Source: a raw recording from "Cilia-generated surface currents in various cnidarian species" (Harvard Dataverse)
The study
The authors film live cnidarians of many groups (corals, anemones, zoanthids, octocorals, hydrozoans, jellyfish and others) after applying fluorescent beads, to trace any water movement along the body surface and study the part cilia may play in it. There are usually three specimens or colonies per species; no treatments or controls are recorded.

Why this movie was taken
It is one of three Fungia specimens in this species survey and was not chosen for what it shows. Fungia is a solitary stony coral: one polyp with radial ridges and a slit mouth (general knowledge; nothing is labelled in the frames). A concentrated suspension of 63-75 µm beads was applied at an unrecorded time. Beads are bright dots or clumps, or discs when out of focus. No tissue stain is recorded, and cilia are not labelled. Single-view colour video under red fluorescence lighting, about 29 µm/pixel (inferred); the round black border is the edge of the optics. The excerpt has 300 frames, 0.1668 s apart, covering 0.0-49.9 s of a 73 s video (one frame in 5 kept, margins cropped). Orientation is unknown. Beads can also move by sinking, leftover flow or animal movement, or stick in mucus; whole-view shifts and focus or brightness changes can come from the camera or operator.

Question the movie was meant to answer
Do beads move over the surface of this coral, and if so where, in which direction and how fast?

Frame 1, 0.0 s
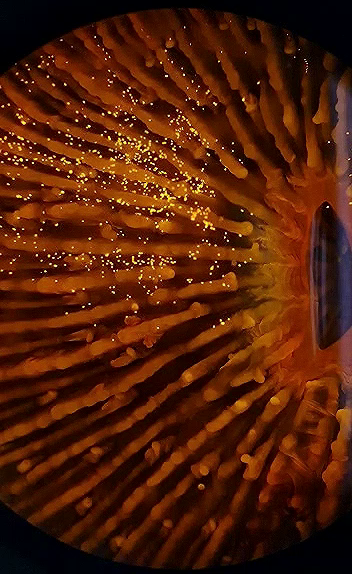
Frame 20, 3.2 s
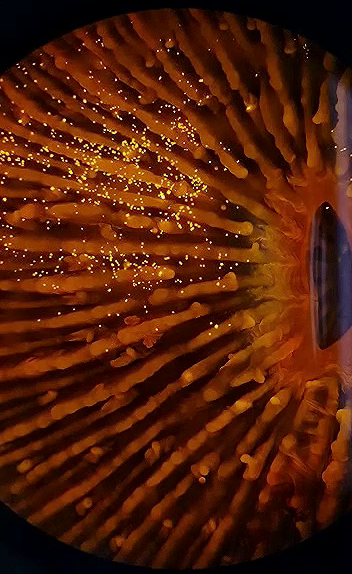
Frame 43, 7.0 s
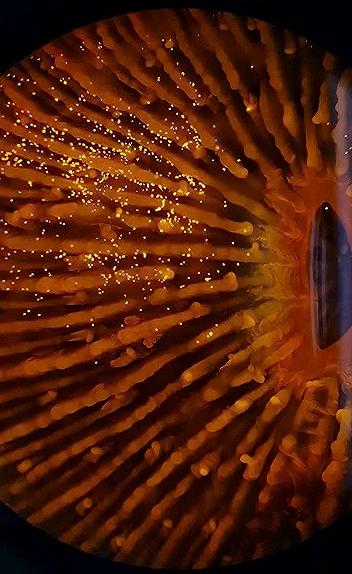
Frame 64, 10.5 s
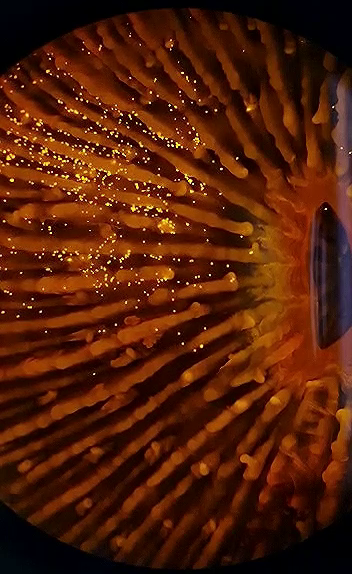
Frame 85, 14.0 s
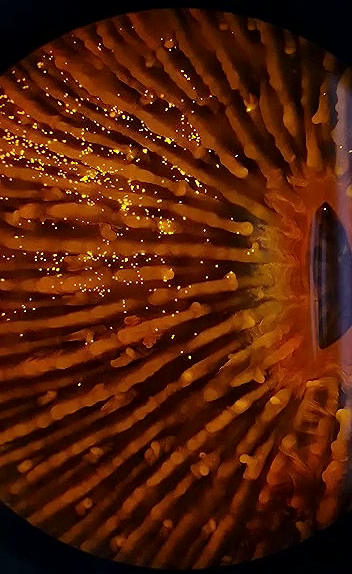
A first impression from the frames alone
Surface bead and overlying beads drift in opposite directions around the mouth, suggesting a sheared or closed circulation. Seen: out-of-focus discs glide straight across the septa from the bare sector toward the loaded one. The sparse-sector bead followed throughout goes outward but also ends, by eye, roughly 10 degrees farther round the mouth toward the bare sector, having crossed septa. Its sideways drift therefore opposes the discs. A clump in the loaded sector also slides toward the bare side as it crosses a septum at about 40-46 s. Inference: the near-surface layer is not dragged along by the water above; a polyp-driven cell with a return limb would fit. Residual flow with a reversed bottom layer in the dish would fit too. The angle is an eye estimate, and septa around a slit mouth are not perfectly radial.

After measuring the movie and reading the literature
Coral's surface beads drift against the water above
In one of three films of a mushroom coral, four fast beads in the water above crossed the ridges one way while the surface beads beneath them moved outward and slipped slowly across the ridges the other way; the cause of that slip is untested and the other two films do not repeat it.

A mushroom coral is filmed from above with beads on and over its ridges. The reader saw blurred beads gliding one way across the ridges and surface beads slipping the other way. I confirm this, in 1 of 3 movies. All five blurred beads travel from the bare toward the loaded side, four at 311-500 um/s and one at about 65. Near each of the four fast ones, in-focus beads slip the opposite way, at 10 to 34 um/s against 249 to 445. The slow bead, the reader's main example, has no surface bead near enough to pair, and the fast one in the bare sector has three.

Over the whole field, 1,112 tracks go outward at about 102 um/s and bareward at 18.8 um/s, [13.1, 23.3] with spatial blocks; 29% of tracks and 4 of 22 blocks go the other way. Five ridge-axis settings and a ridge-crossing count, 608 against 418, agree on direction. Drift is weak in two of six sectors. The 10-degree eye estimate overstates it, because ridges are not radial, and two long sparse-sector tracks show no sideways drift.

Could the data handling have made it? The background is fixed. The view is a 2-D projection: sinking or an oblique view of ridge flanks could add apparent sideways motion of this small size, and camera tilt was not measured. Overhead speeds above 300 um/s exceed the stated sinking limit of 167 um/s, so they are not settling alone. The excerpt is 50 of 73 s, and fast discs appear only in the first 20 s, so persistence of the overhead flow is unknown.

The water and the surface are therefore decoupled here; two descending beads slow as they sharpen, though a third keeps its speed. I infer leftover flow over a surface layer moved by the coral. Straight one-way paths past the mouth argue against a polyp-driven closed cell, but no vertical motion was measured. Why surface beads slip sideways is open. Sinking down a slope fits one clump sliding into a groove, yet larger spots do not slip faster. A reversed bottom layer and oblique ciliary beat both remain.

Neither other specimen repeats it: 0 of 7 clear pairs opposed. The source paper, PMC13111671, reports outward currents along Fungia ridges and, in the text read, does not split layers. A ciliary layer under independent flow is known in Porites. Rotating the coral and arresting its cilia are the deciding tests; neither could be run.

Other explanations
For the sideways slip:
(1) Reversed bottom layer of a dish-scale cell, ~30%. Fits the sign in most sectors and absence elsewhere. Tracks starting after 30 s still slip at 20.4 um/s [13.3, 26.3], when no fast disc is left to show the overhead flow, so the link is untested.
(2) Ciliary transport oblique to the septa, ~22%. Fits persistence and lack of size dependence; against: none in movie 3, small in movie 2.
(3) Polyp-driven closed cell with a return limb, ~8%. Against: straight one-way overhead paths and no repeat. No vertical velocity, return limb or closure was seen; this is not a direct refutation.
(4) Projection or axis bias, ~10%. Oblique viewing of ridge flanks could add apparent sideways motion; the five axis settings and crossing count do not test camera tilt.
(5) Spreading of the bead pile: beads would part to both sides; the sign is the same on both sides. Unlikely.

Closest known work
PMC13111671 (opened, passages and Methods): nearest; same movies. Same: outward transport along ridges. Different: no layers, no sideways slip. Left as new: the locally paired opposed sideways motion in one specimen, cause unknown.
PMC7200650 (opened, passages): Porites lutea in a flow chamber; ciliary vortices 200-500 um across under laminar parallel flow, absent with arrested cilia. Same idea of a cilia-run layer under independent flow; different species, scale and controls.
PMC13319206 (opened, passages): black-coral ciliary vortices, some counter-rotating between polyps; different taxon and geometry.

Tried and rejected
Camera drift: rejected. Axis choice: five settings agree. Early transient as sole cause of the slip: present in all six time bins and in tracks starting after 30 s.
Results against my reading: the first automated disc-versus-surface comparison found motion more than 90 degrees apart in only 2 of 9 and opposed mouth-centred sideways signs in 3 of 9; most of those detections are bright clumps and near the slow disc it matched the disc to itself, so a check excludes self-matches and uses septum coordinates. The size test goes against sinking. Disc C does not slow. The tensor bin at 40-70 degrees has opposite sign (-27 um/s, 8 tracks); these include pieces of the slow disc.
The follower on C jumps to a surface clump near frame 61 and is not used there.

